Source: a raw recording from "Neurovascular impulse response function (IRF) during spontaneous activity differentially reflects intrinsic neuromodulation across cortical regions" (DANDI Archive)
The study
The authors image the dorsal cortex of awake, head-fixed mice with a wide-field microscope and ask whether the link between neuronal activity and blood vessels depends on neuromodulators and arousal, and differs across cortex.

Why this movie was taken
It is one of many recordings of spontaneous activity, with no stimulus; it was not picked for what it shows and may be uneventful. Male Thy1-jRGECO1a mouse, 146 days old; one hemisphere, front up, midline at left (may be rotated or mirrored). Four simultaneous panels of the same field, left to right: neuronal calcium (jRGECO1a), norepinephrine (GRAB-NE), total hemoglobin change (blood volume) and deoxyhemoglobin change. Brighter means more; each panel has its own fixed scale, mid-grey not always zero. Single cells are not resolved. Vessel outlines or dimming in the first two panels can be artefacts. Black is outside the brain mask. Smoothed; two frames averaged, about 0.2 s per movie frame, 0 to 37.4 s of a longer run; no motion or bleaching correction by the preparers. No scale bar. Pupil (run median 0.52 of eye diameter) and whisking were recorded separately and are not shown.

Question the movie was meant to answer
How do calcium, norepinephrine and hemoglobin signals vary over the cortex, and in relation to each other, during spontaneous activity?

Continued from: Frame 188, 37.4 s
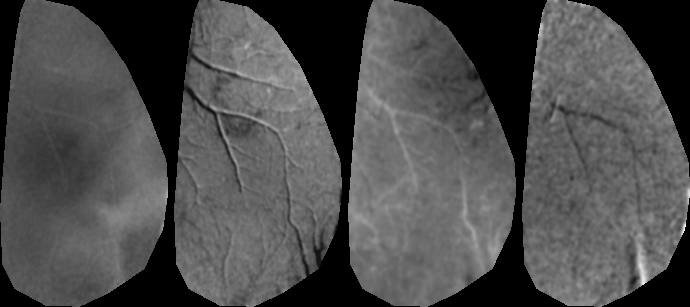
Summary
Pyramidal neurons of the dorsal cortex fired in recurring regional bursts. In central cortex pial arteries filled about 0.6–1 s later, while deoxyhemoglobin fell in tissue and draining veins. Activity already under way at 0.0 s was followed by arterial filling near 1.0 s, lowest tissue deoxyhemoglobin near 1.4 s and an undershoot by 3.0 s, when arterioles probably constricted. A burst moved from lateral to medial and posterior cortex at 7.0–8.2 s, and filling followed in the same order until about 9.2 s. The largest later episode began at 12.2 s. Calcium peaked at 14.0 and 15.4 s; blood volume first dropped briefly at 14.0 s, then peaked at 16.2 s, and veins were strongly washed out at 16.8 s, after the neurons had quieted. From 20 s, smaller cycles recurred roughly every three seconds, with venous deoxyhemoglobin rising during undershoots (for example 32.0 s). At 37.4 s posteromedial arteries were refilling while anterolateral ones stayed depleted. GRAB-NE mostly mirrored blood volume; only its surge at 14 s clearly exceeded that mirror.

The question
The movie answers this partly. Calcium varied most by region, as patches, bands and arcs, often starting at the lateral edge (7.0, 18.8, 31.8 s). Coupling to blood volume was uneven: central blood volume followed local calcium closely (correlation above 0.8 at 0.6–1 s), frontal blood volume weakly, and posterolateral blood volume hardly at all. Weak activity also brought no local filling posterolaterally at 24.0 s and laterally at 30.0 s. Deoxyhemoglobin was more uniform, falling about 0.6–0.8 s after calcium in most areas, with veins only 0–0.2 s behind tissue. GRAB-NE showed no focus matching calcium and ran opposite to blood volume, 0–0.2 s behind it, here as in another run of this mouse and in a second animal, which incompletely corrected hemoglobin absorption largely explains. At 13.8–14.2 s it rose about 1.5% more than hemoglobin predicts, while the separately recorded pupil was widening (0.53 to 0.57 of eye diameter), so norepinephrine release is likely there. Noradrenergic axon activity precedes pupil dilation in other mice (PMC5105162). The pupil was wider in both large episodes (0–1.5 and 13.5–16.5 s) than in most of the later small cycles, so bursts and blood volume grew with arousal. One event cannot show whether norepinephrine constricted vessels.

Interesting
1. Arteries undershot after most dilations, and repeatedly in frontolateral branches (9.2, 25.2, 31.0 s); at 14.0 s blood volume also fell as deoxyhemoglobin rose, before the main dilation. This could be active constriction, by norepinephrine or inhibitory neurons, or vasomotion. The undershoot is fairly certain, its cause is not. Blocking adrenergic receptors while measuring arteriole diameter by two-photon imaging would test it.

2. Late cycles were nearly regular, and blood volume partly recovered before a broad burst (from 35.4 s). Vasomotion may set part of the rhythm, but about 0.3 Hz is faster than the 0.05–0.25 Hz usually given for it (PMC12361817), and clear central filling still waited for the burst. Confidence is low. Coherence over the whole run, and tests with neuronal firing silenced, would help.

3. As the pupil reached its smallest (33–36 s), posterior and then frontolateral cortex sank to the lowest calcium of the movie (34.0 and 35.6 s) beside still-active neighbours. Blood absorption cannot explain it, because blood volume was not high. Local pauses in firing during low arousal are likely, as in drowsiness; electrodes in one such area, or sleep scoring, would test this.

